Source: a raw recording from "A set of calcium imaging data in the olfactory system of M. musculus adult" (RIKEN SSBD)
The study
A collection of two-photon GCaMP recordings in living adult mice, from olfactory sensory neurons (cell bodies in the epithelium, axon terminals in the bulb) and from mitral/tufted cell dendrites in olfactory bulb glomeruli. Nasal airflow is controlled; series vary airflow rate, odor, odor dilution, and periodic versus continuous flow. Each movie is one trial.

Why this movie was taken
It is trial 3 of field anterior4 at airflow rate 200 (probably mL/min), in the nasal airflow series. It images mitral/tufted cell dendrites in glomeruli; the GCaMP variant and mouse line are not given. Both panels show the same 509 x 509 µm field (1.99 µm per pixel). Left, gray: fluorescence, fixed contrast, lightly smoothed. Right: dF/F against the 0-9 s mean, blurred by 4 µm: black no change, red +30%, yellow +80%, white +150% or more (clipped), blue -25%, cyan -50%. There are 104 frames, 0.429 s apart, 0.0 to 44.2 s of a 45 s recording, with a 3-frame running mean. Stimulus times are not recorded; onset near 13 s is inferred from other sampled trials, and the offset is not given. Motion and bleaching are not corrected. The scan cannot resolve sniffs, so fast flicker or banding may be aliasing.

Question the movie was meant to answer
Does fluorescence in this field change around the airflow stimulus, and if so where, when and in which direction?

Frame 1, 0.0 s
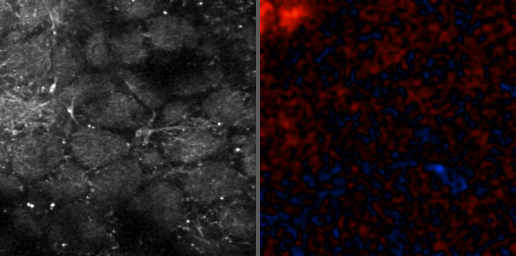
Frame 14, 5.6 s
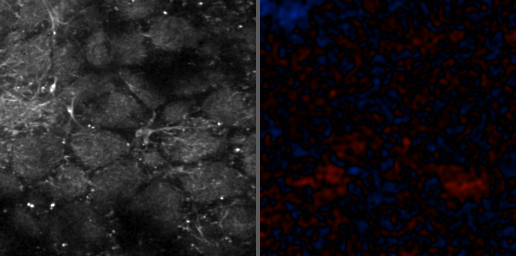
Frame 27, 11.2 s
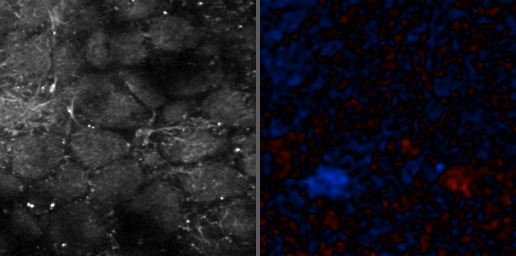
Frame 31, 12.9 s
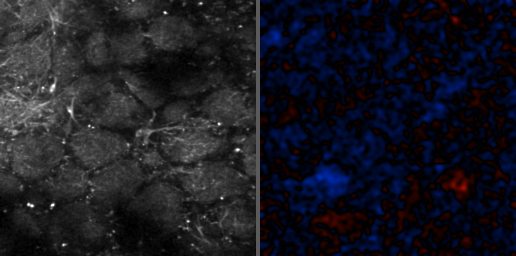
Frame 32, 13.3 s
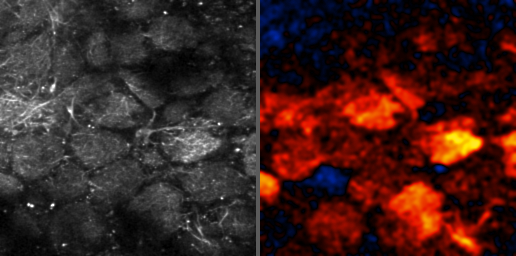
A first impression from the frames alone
The glomeruli that wander most before the stimulus are among those later pushed below baseline. Frames: before 12.9 s the clearest glomerulus-shaped swings are in the glomerulus below the leader, its opposite lower counterpart and the corner region. All three fall below their means during the later response, while the leader, its neighbour and the lower active glomerulus are quiet beforehand and respond strongly. The larger of the two lowest glomeruli is also weakly raised at 9.9 and 12.9 s before being suppressed. Inference: spontaneous fluctuation may mark tufts with high tonic drive, which have room to be suppressed; quiet tufts would not show suppression even if inhibited. If so, baseline variance could predict response sign. The notes treat wandering and suppression separately.

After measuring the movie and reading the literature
Restless glomeruli tend to be dimmed by airflow
In one patch of one mouse's olfactory bulb, seven of the ten glomeruli that flickered most before airflow were later dimmed during it, against two of the other sixteen, but in a repeat trial this link was weaker and how much a glomerulus flickered did not set how much it dimmed.

What would establish a cause could not be tested here: tonic firing, a block of inhibition, a no-airflow trial or another animal. One required test came out against the mechanism: among the 15 glomeruli not excited late, fluctuation does not significantly predict the late response (trial 3 rho -0.32, p=0.24; trial 4 -0.11).

Most glomeruli in this field brighten when the response begins near 13 s, but nine of 26 measured regions in trial 3, and ten in trial 4, later sit more than 5% below rest. The first reader noticed that those wandering most beforehand are among the dimmed ones. That is correct. The three named regions rank second to fourth for noise-corrected fluctuation and fall 20, 10 and 13%, while the leader, its neighbour and the lower active glomerulus are quiet. Of the ten most restless regions, seven are later suppressed, against two of the other sixteen. The most restless spot, unnamed by the reader, is not suppressed.

In trial 3 fluctuation and late response are negatively related (rho -0.65; -0.56 detrended). This survives brightness and noise controls, moved outlines, a blind grid and the colour panel. Smoothing and projection act alike on all regions and cannot produce it, though slow wandering could be aliased sniffing and axial motion is not excluded.

Trial 4 repeats it more weakly: six of ten against four of sixteen. The suppression map is nearly identical (0.98), and trial 3 fluctuation predicts it (-0.59). Trial 4's own fluctuation gives -0.42, but only -0.22, not significant, when detrended. The glomerulus below the leader wandered a quarter as much in trial 4 yet fell the same 20%. Fluctuation thus marks which glomeruli tend to be suppressed, not how deeply.

Two readings remain. Tonic drive may leave room for suppression: fluctuation after the stimulus also predicts the response (-0.63 in both trials; weaker without two rebounding glomeruli), and strong shrinkage of fluctuation during the stimulus occurs in 10 of 19 suppressed region-trials and 0 of 11 flat ones. But flat glomeruli also shrink moderately in trial 3. Alternatively, strongly driven glomeruli are simply quiet at rest: suppressed barely separate from flat by pre-stimulus variance (AUC 0.62-0.68). Hidden inhibition of quiet tufts is untested.

The nearest opened paper, PMC11908152, models suppression of spontaneously active inputs; PMC8059884 ties suppression to reduced ongoing drive. What is left as new is the variance-sign test in one field. The probable source and one airflow paper were unavailable.

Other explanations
1. Excitation class, not room for inhibition (about 40%): glomeruli strongly driven by airflow are quiet at rest and all others wander more. For: suppressed v flat AUC only 0.62-0.68 from pre-stimulus SD; no significant grading among non-excited ROIs. Against: post-stimulus SD separates suppressed from flat somewhat better (AUC 0.70-0.80); strong quenching is confined to suppressed ROIs (10 of 19 v 0 of 11).

2. Baseline coupling or regression to the mean (about 5%): a high pre-stimulus mean makes the late value look low. For: the opposite glomerulus in trial 3 stays within its own range. Against: trial 3 SD predicts trial 4, and two named glomeruli stay below their post-stimulus level too (-9.8% and -14%).

3. Slow drift, focus change or bleaching (about 5%): for, rho weakens when detrended, mainly in trial 4, and axial motion cannot be excluded. Against: XY shift below 0.3 px; below-leader and opposite glomeruli are uncorrelated before the stimulus (r -0.01); dimming follows glomerular outlines.

4. Dim baseline, shot noise or rendering (about 5%): against, split-pixel SD, partial rho -0.67, absolute units -0.45, colour panel -0.60. For: the two dimmest glomeruli have uncertain percentages, because the display offset is unknown. The 3-frame running mean, contrast clip and ROI averaging act alike in every ROI and cannot create glomerulus-specific sign, but they blunt fast fluctuation, and sniff-rate activity could alias into slow wandering.

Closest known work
Nearest opened: PMC11908152 (passages), two-photon imaging of awake mitral/tufted glomeruli plus a model. Same: suppression in subsets of glomeruli, growing with excitation; the text notes that purely decreasing responses can arise when spontaneously active inputs are suppressed. Differs: odor not airflow; no test of baseline variance against response sign in the passages read. Left as new: only that test, in one field and two trials.

PMC8059884 (passages opened), eNeuro 2021, glutamate and calcium imaging of mitral/tufted glomeruli. Same: suppression and spontaneous transients; it attributes suppression to reduced ongoing excitatory drive. Differs: odor, and no variance-sign relation in the passages read.

PMC3610170 (passages opened): resting fluorescence higher in awake mice, in line with higher spontaneous activity; no link to response sign in the passages read.

PMC12506969 (passages opened): airflow sensing; cites Iwata 2017 and Wu 2017; not about baseline variance.

PMC5099913 (passages opened): not relevant to sign.

PMC6596515 (Wu et al. 2017, airflow-evoked bulb activity): tried, not in the open collection. It could contain a baseline-rate v airflow-response analysis.

That only active cells can show suppression in calcium signals is established knowledge.

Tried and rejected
Grading by variance among non-excited glomeruli: not significant in either trial. Change in variance predicting change in suppression: no consistent relation. Opposite-phase coupling of below-leader and opposite glomeruli: r -0.01 and -0.17, absent. Quenching as a property unique to suppressed glomeruli: not clean in trial 3, where the flat median halves too. A first grid test let dim tiles leak into the null and was replaced by a masked, detrended shift/flip null. Shot noise, brightness and XY motion rejected as sufficient causes. A syntax error was rerun as a check. Excluding the two rebounding glomeruli and using the colour panel were added as checks: trial 3 holds (-0.58 and -0.60), trial 4 weakens to -0.31 (p=0.14) in gray and is -0.46 in colour.

